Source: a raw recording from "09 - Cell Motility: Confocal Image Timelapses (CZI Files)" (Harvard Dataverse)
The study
Live cells with a constitutive red fluorescent reporter were imaged hourly in hydrogels (3D culture inferred) to track motility. Cell type, species and gel composition are not stated. There are three conditions (Control, Stiff, CondMed; inferred to mean untreated, stiffened gel and conditioned medium), each with three gels and three fields per gel, in four sessions.

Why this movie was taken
It is one field of that collection: Control, gel 3, field 3, first session, and was not chosen for its content. Left: red reporter in grey, maximum projection of 27 confocal planes (nominal step 5.67 µm). Right: the same signal in red over brightfield (middle plane only), used by the authors to track gel drift. Both panels show the same 639 µm field. 11 frames, 1 h apart, labelled hours 2-12; what hour 0 marks is unknown. Drift in xy and focus is uncorrected, so motion shared by the whole field is gel or stage drift, and cells may brighten or fade by entering or leaving the imaged depth. The brightest parts saturate. Cells without red may lie outside that depth; large round outlines are unidentified.

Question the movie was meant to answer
Do individual cells in the control gel change position or shape over these hours, beyond any drift of the whole field?

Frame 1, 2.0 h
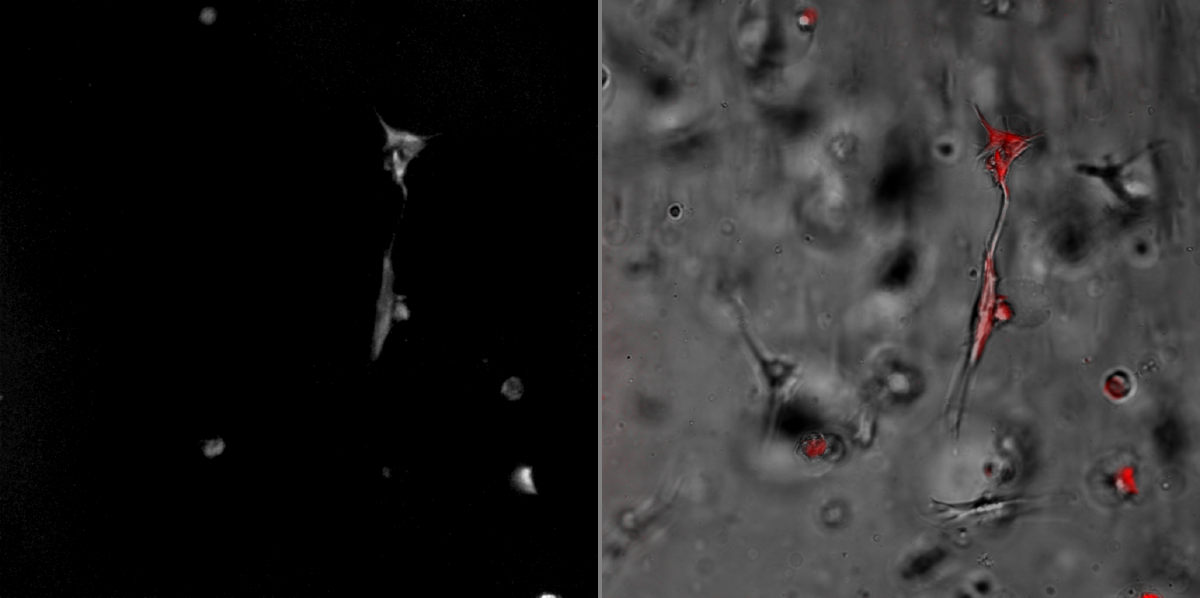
Cells embedded in a hydrogel are spreading through it to different degrees, and the spread ones look mesenchymal, probably fibroblast-like, although their type is not stated. In other 3D gels, such cells push out actin-rich protrusions, grip the matrix through integrins and pull with actomyosin. To move the body forward, they must also loosen, degrade or squeeze through the mesh, so a cell can reshape its processes for hours without travelling. Hourly imaging of this control gel tests which of these happens beyond shared drift.

At 2 h, two reporter-positive bodies dominate. The upper one is branched, with several pointed processes, which suggests it is probing or anchored in several directions. The lower is a spindle about 120 µm long. A thin strand joins them in brightfield but carries little reporter, as expected of a slender process holding little cytoplasm; whether it is a cell-cell contact or one cell's extension is unclear. The spindle's tail also continues beyond its labelled part. A rounded knob on its flank could be a bulge or a small neighbouring cell. Elsewhere, compact rounded reporter-positive cells have not spread, or have retracted, and elongated cells without visible reporter lie nearby. One frame cannot show which are moving.

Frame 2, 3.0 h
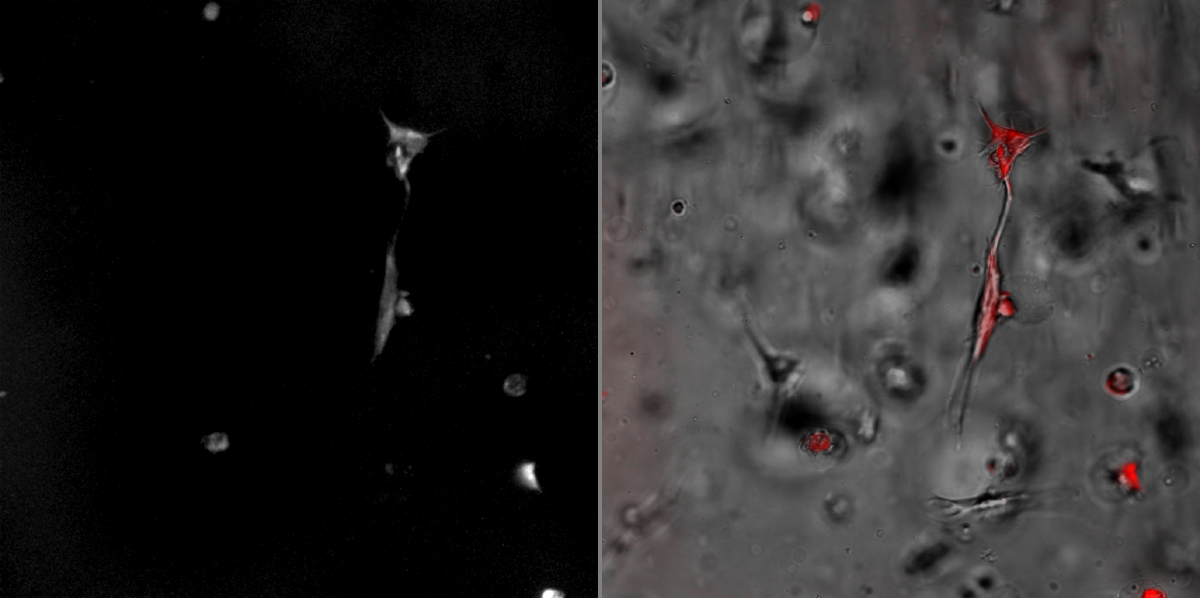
Over this hour the labelled cells held their places in the gel, while an unlabelled neighbour seems to have withdrawn a process. The branched cell, the spindle and the compact rounded cells all shifted together by about 5 µm, as did unlabelled structures around them, so this is gel or stage drift rather than migration. A crawling cell would have changed position relative to its neighbours, and none of the labelled cells clearly does.

The branched cell keeps its pointed processes, and the strand and the spindle's long tail persist. Reporter now reaches about 5 µm farther down that tail as a narrow tip, which could be cytoplasm entering it. The spindle's knob stays in place, so it is not a fast, transient bleb, though a stable bulge or an attached cell both remain possible.

The unlabelled branched cell to the right of the pair has lost most of the thin process that ran up and away from it. Its other arms stay sharp, so local retraction is likelier than a focus shift, though a tilted process could also fade.

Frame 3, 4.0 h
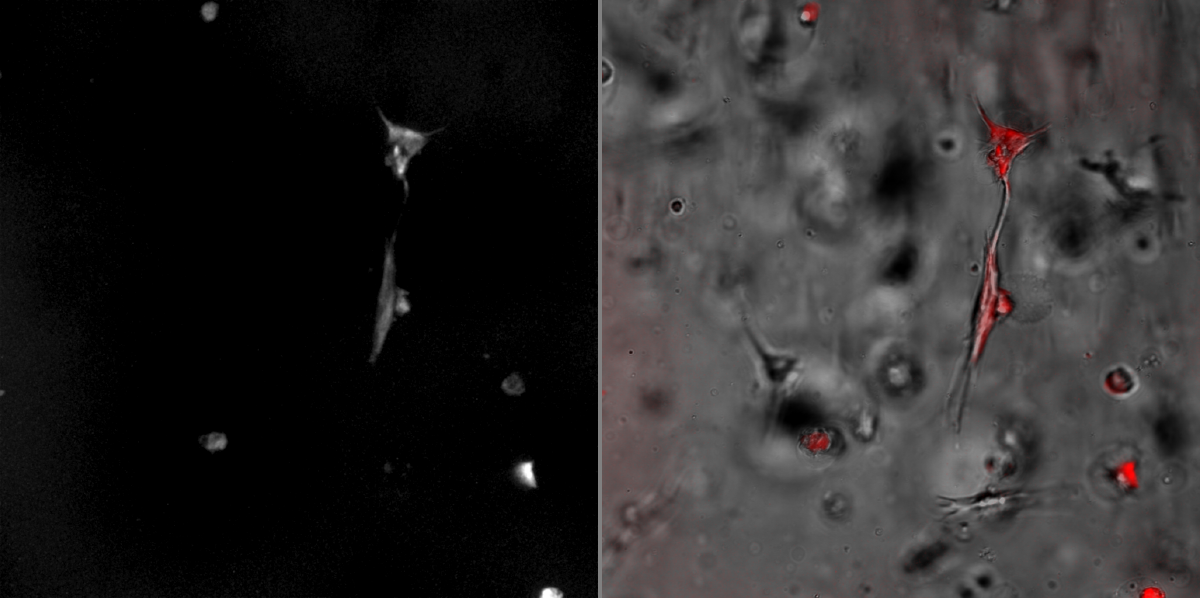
The labelled cells again stay put, but they are adjusting their shapes. They share a shift of only about 2 µm with the surrounding structures, so the drift has slowed and no cell body has migrated. The spindle's knob has joined the small reporter-positive patch just above it, making one longer body against the flank; this suggests spreading or bulging along the spindle. Reporter also reaches a few micrometres farther down the spindle's existing tail.

A fine process beside the spindle's upper end now seems to reach several micrometres farther along the strand. Below the spindle, the unlabelled elongated cell has a rearranged, frayed left end that seems slightly drawn in. Such changes would fit actin-driven probing and local release of adhesions while the body stays anchored, but a small focus change could also produce them, as both are seen mainly in single-plane brightfield.

The thin process of the unlabelled branched cell has not returned, and only its far end remains as a dark spot, although the cell's other arms are sharp. This supports retraction, or thinning below visibility, over a focus shift.

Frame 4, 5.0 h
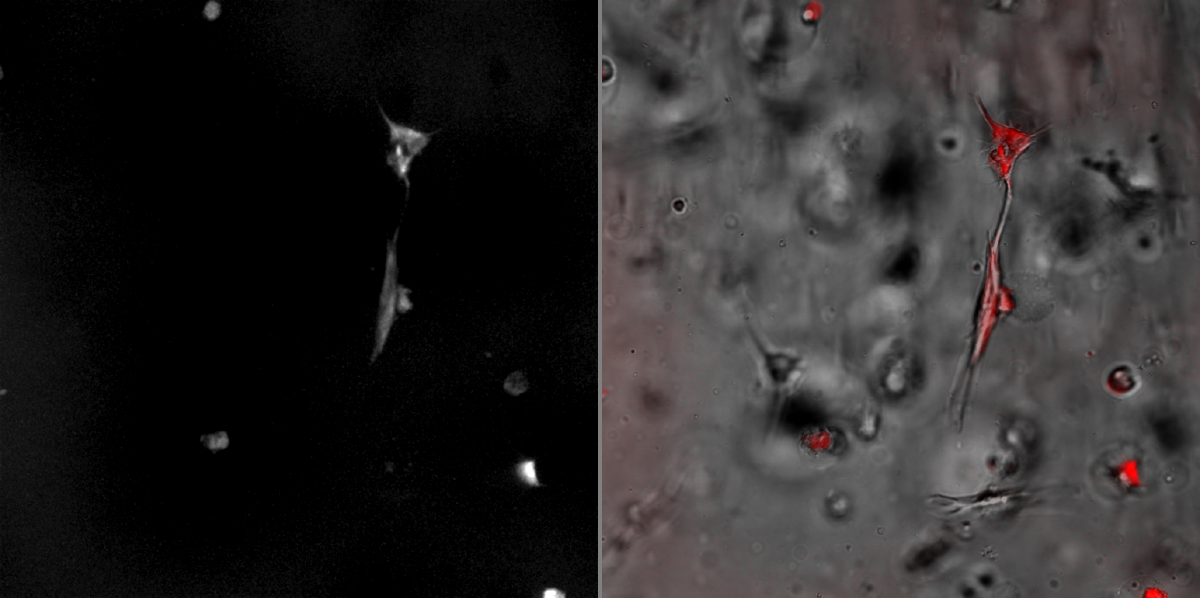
The unlabelled elongated cell below the spindle now appears to be extending its left end. Its forked tip lies roughly 10 µm farther out, against a shared drift of about 2-3 µm the other way, while its midbody stays in place. The slight drawing-in suggested at 4 h was therefore not a lasting retraction. Reversal within an hour or two would fit a process that tests the gel through cycles of actin-driven extension and adhesion release, although a tilted tip coming into focus could look similar.

Left of the spindle's tail, a rounded unlabelled cell-like body has a more elongated, irregular core. It may be deforming in place, but it is out of focus.

The labelled pair remains anchored. The branched cell's processes, the strand, the knob and the tail keep their arrangement, and the fine process beside the spindle has not clearly advanced further. So far the activity is at cell ends, without travel of any labelled cell body.

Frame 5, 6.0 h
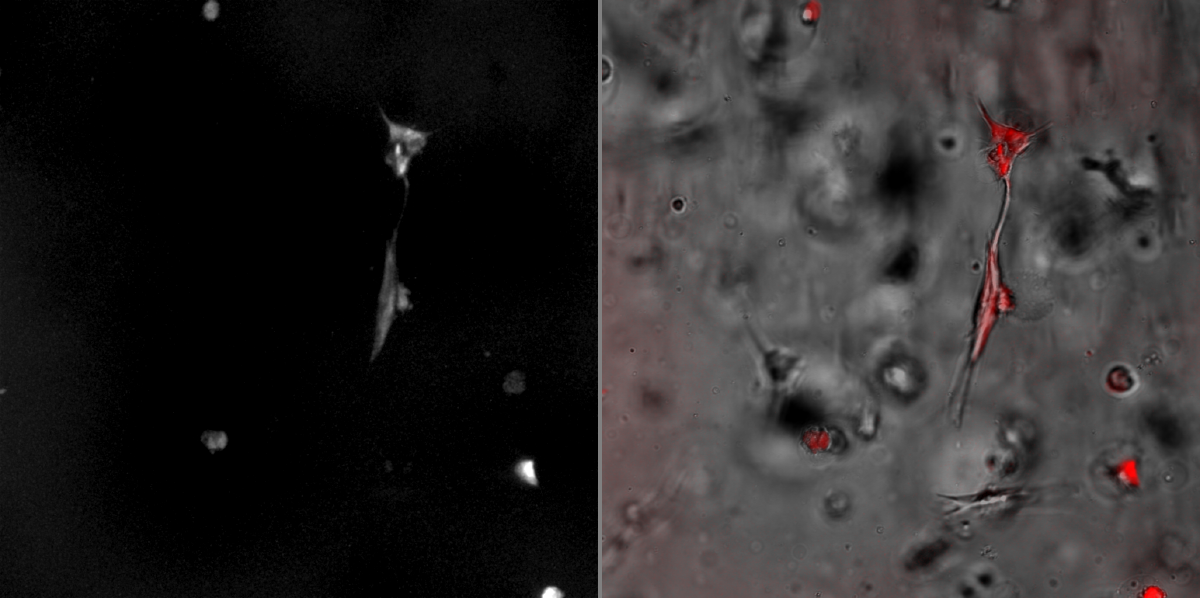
The unlabelled elongated cell below the spindle has pulled its left end back in. Its forked tip now lies roughly 10 µm closer to the cell body and is splayed into fine strands, while the midbody holds its place and the shared drift is only about 1 µm. The extension seen at 5 h was therefore not kept. This second reversal fits actin-driven probing in which new adhesions fail to hold and the process retracts, although a tilted tip leaving the focal plane could still contribute.

Left of the spindle's tail, the unlabelled body has a rounder outline again, so its earlier irregularity was either a passing deformation or a focus effect. The rounded reporter-positive cell nearby is reshaping without travelling: its dim upper left side has filled out into a broad shoulder, and a small bump stands out beneath it.

The spindle's knob is narrower, more lobed and reaches about 2 µm farther up the flank, which suggests it is spreading along the spindle. The branched cell, strand and tail remain anchored, so there is still no net migration.

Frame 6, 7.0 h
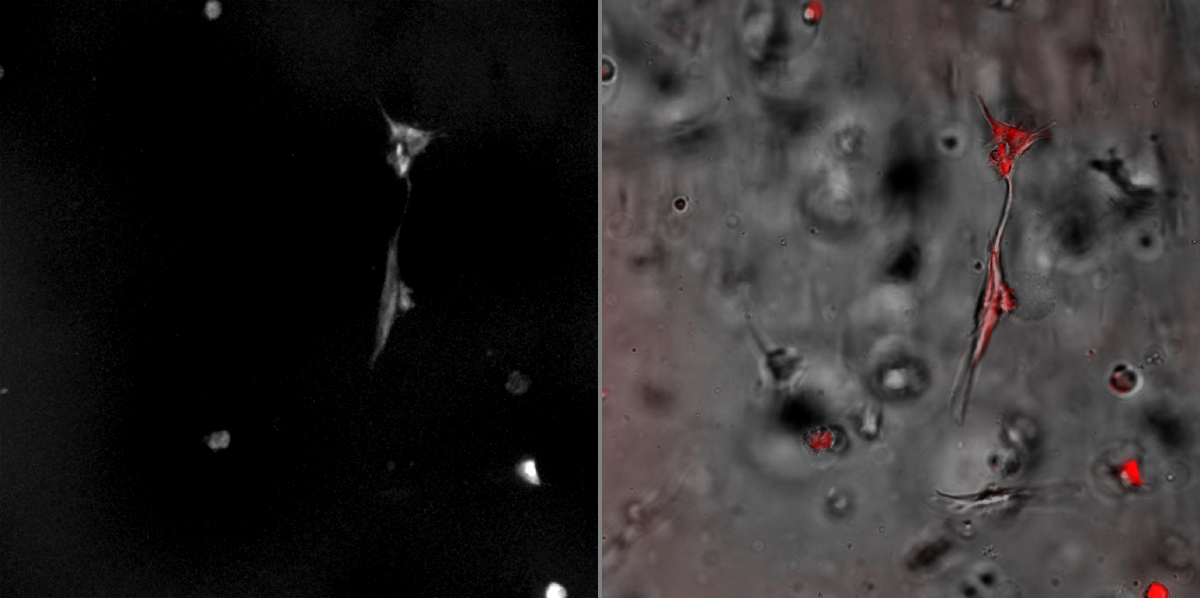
The labelled cells remain anchored through this hour, while an unlabelled neighbour draws in an arm. The labelled bodies share a shift of about 2-3 µm with nearby gel structures, so none has migrated. The unlabelled branched cell right of the pair shortens its left arm by about 6 µm beyond that drift while its lower part stays put, which suggests local release of adhesion followed by contraction.

On the branched reporter-positive cell, the reporter seems to reach farther along the processes facing away from the strand, with a faint second line beneath the existing right-hand one. This could be cytoplasm entering a slender branch or a new actin-driven protrusion, but a depth change could also reveal it. Reporter also reaches several micrometres farther down the spindle's tail.

The unlabelled elongated cell has gathered its splayed left end into a curved tip without repeating the extension of 5 h, which probably reflects rearranging adhesions or a focus change. The spindle's knob is still lobed, and keeps lengthening slightly along the flank. The strand and tail persist, consistent with stable anchorage.

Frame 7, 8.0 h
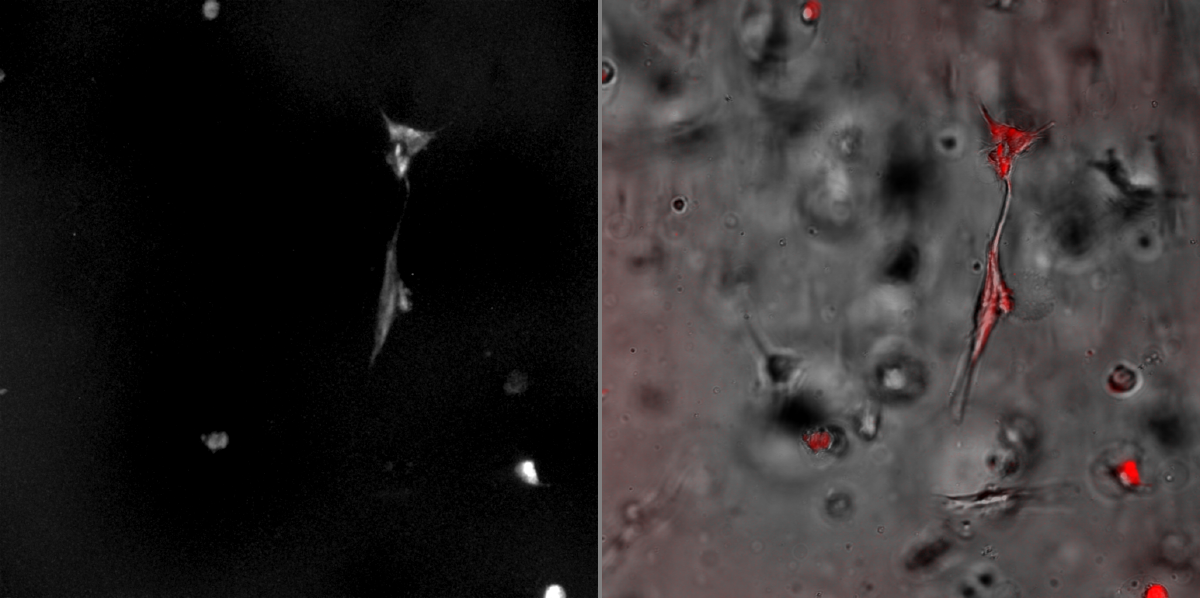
The cells still hold their places, while fine cell edges keep changing. The branched cell, spindle and rounded cells share only about 1-3 µm of shift with the gel, so none has migrated.

The branched cell's upper process now shows reporter several micrometres less far out, and the faint second line by its right-hand process is no longer distinct. The reach noted at 7 h was therefore not a sustained advance; brief probing followed by retraction, or a depth change, would fit. Fine hairs seem clearer along its left flank, possibly filopodia or retraction fibres coming into focus.

The spindle's knob is longer and narrower, stretched along the flank, so its surface is being remodelled while it stays attached. The saturated cell at lower right now shows a faint, thin process roughly 15 µm long from its lower corner.

The unlabelled elongated cell's curved left tip is flatter and less distinct, so further withdrawal cannot be separated from focus. The unlabelled branched cell has thickened a short stub on its upper side. The rounded reporter-positive cell left of the spindle's tail has a small bud at its left side without travelling, perhaps showing limited cortical activity.

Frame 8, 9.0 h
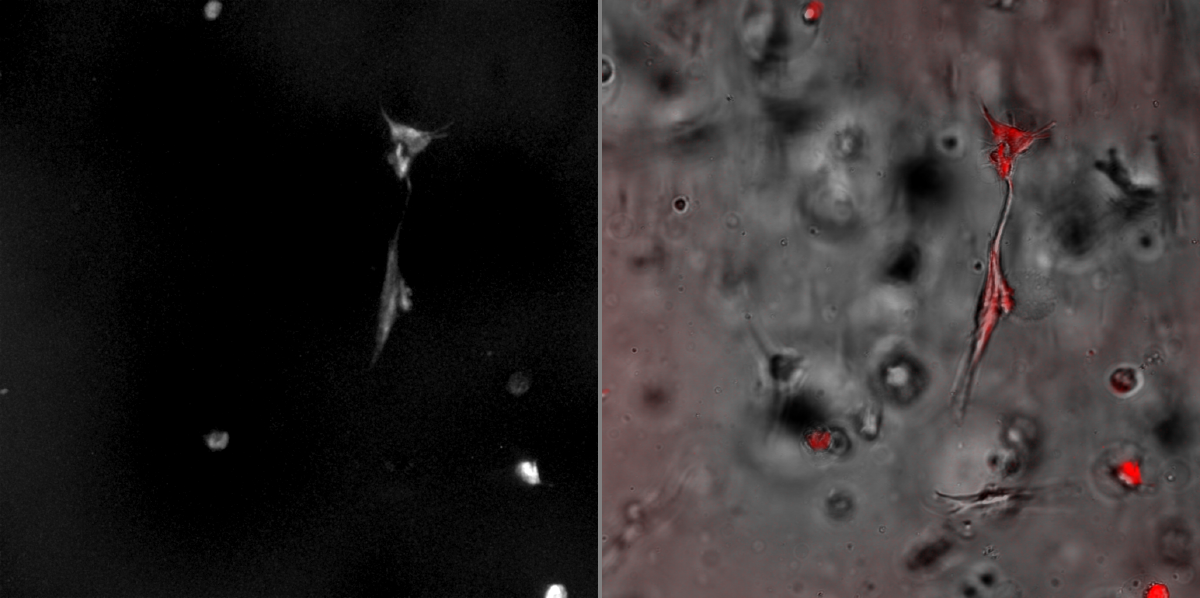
The first candidate for a body moving through this gel is not one of the labelled cells. A dark, unlabelled body left of the strand lies roughly 20 µm closer to it than at 8 h, and its drawn-out blur has become rounder. The similar body just below and the labelled cells share only about 1-3 µm of shift, so gel drift cannot explain it. This could be a cell crawling in another plane, but the body is too defocused to identify, and tilting, changing shape or loose debris remain possible.

The reporter-positive cells stay anchored. The branched cell again shows a second line beneath its right-hand process, reaching several micrometres beyond the 8 h edge; its return fits repeated probing or a slender branch passing in and out of view. Its flank hairs persist, while the strand, knob and tail keep their arrangement.

The unlabelled elongated cell's left tip is curved and sharp again, so its 8 h flattening was not lasting withdrawal. The lobed rounded cell is compact once more.

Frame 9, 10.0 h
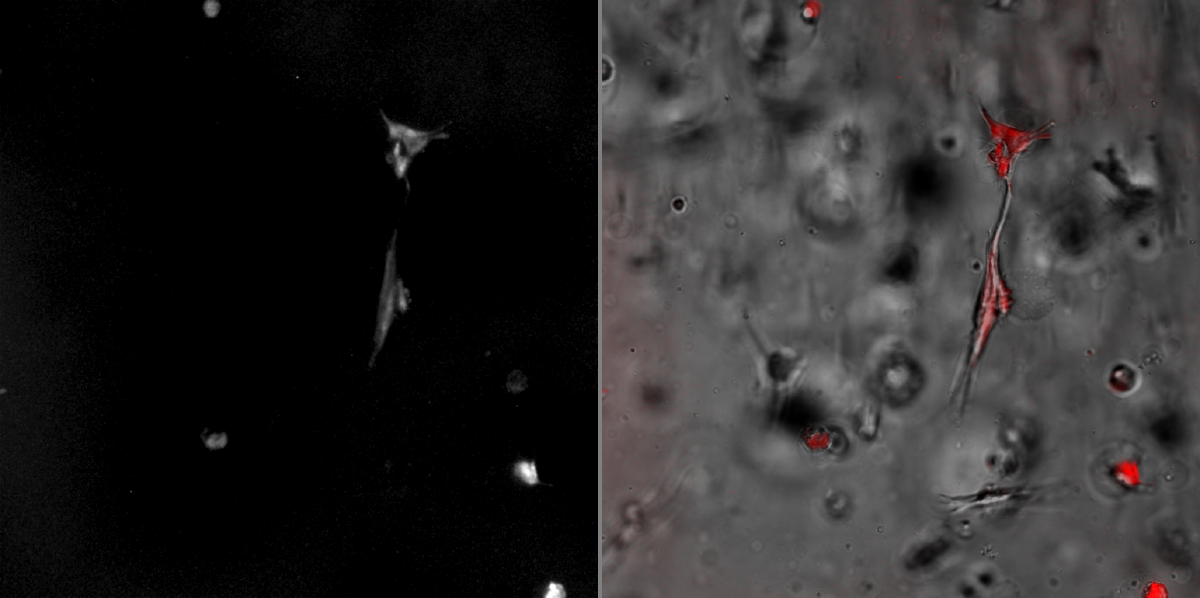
The branched reporter-positive cell now has a well-filled second process, and a rounded cell is reshaping its edge, both without crawling. The line beneath the branched cell's right-hand process is brighter and longer than before, standing about 20 µm out from the body. It has lasted since 9 h and has a brightfield outline too, so a new or refilled protrusion is now more likely than a depth effect.

On the rounded reporter-positive cell left of the spindle's tail, a small lobe, several micrometres across, stands out from the upper left side, where only a faint fringe was visible at 9 h. The cell budded on that side at 8 h, so this is probably recurring edge activity. Single blebs elsewhere grow in about 10-30 s and retract in 1-2 min [PMC4632591]. One frame therefore cannot distinguish a bleb from a slower actin-driven protrusion, and a fragment at the surface remains possible.

The dark body left of the strand has stayed near its 9 h position. The unlabelled elongated cell's left tip is fainter and several micrometres farther in, which fits another partial withdrawal or defocus. The strand, knob and tail persist.

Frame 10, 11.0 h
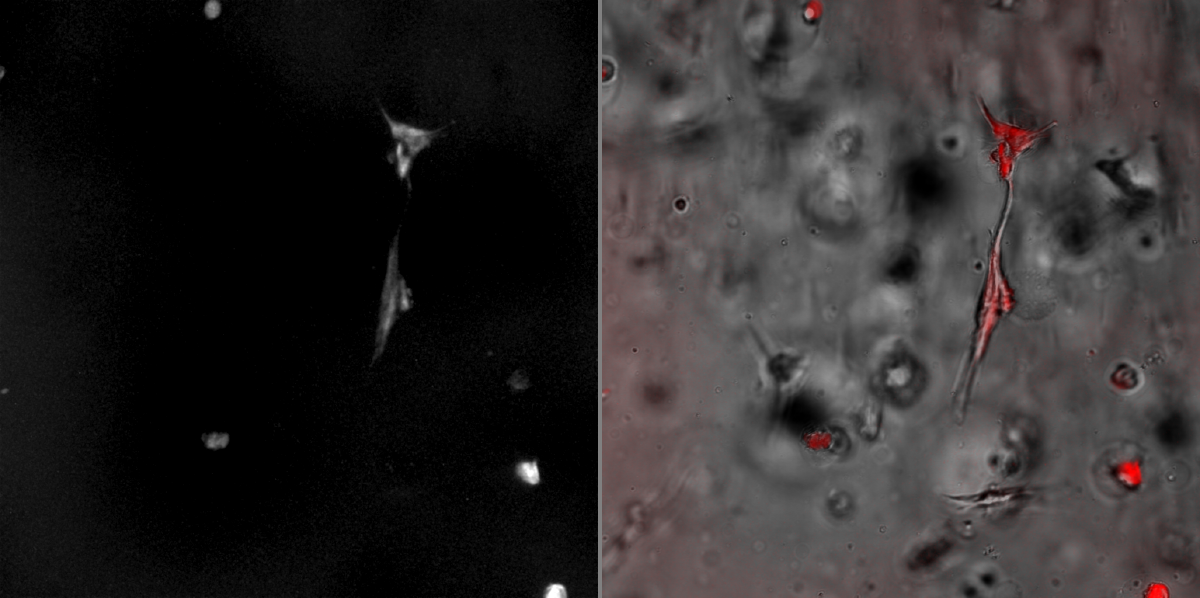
The unlabelled branched cell right of the pair is changing its processes. The short stub that joined its upper side to a small dark knob has withdrawn, leaving the knob detached, while a thin process now runs about 15-20 µm from its upper right corner. The texture of its lower part is unchanged, so a focus shift alone does not explain this; it probably withdraws one protrusion as it extends another.

The rounded reporter-positive cell left of the spindle's tail has drawn its small lobe back to a low shoulder, while its body moved just 2-3 µm with the gel. The lobe may have been a short protrusion that failed to hold, or one of a series of brief blebs, although it could also have rotated out of view.

The branched reporter-positive cell shows faint reporter several micrometres farther along its upper process, but less in the second right-hand process, so its probing remains reversible or its tips vary in depth. The saturated cell's thin process is no longer visible, as if withdrawn.

The strand, knob and tail hold their arrangement, and no labelled body has migrated. The unlabelled elongated cell shows less of its fine right end, perhaps through focus.

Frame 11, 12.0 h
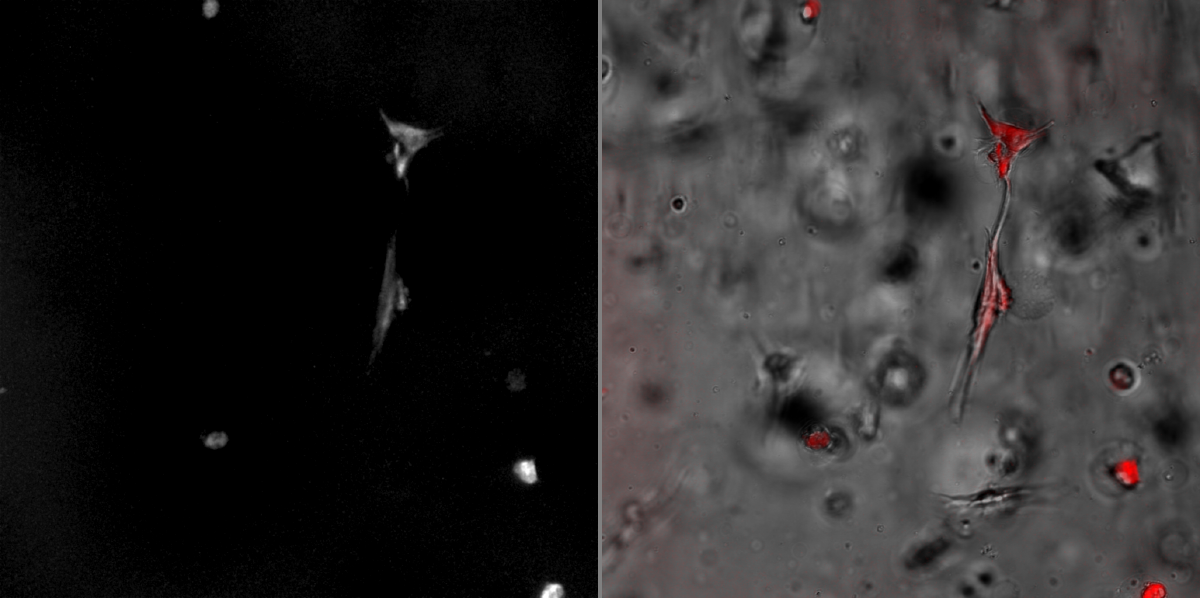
The unlabelled branched cell right of the pair now bears a long, dark process of about 45 µm toward the upper right, roughly 25-30 µm beyond the start seen an hour ago. The rest of the cell and its left arm stay as they were, so a general focus shift does not explain it. It follows the path of the thin process lost early on, so the cell may be extending along an old track or refilling a thread too thin to see; tilt into the focal plane remains possible.

The labelled cells end the movie still anchored. The branched cell's faint upper reach has shortened again, and its right-hand process shows less reporter at the tip although its brightfield outline persists, which suggests less cytoplasm in a thin tip or a depth change. The rounded cell left of the spindle's tail is smoother, its shoulder reduced to a faint fringe.

The unlabelled dark body left of the strand has shifted again, by about 9 µm toward the strand and down. This strengthens the case for a moving cell, though it is still too defocused to identify.

No labelled body clearly travels beyond drift; strong anchorage or a confining mesh probably explains this.

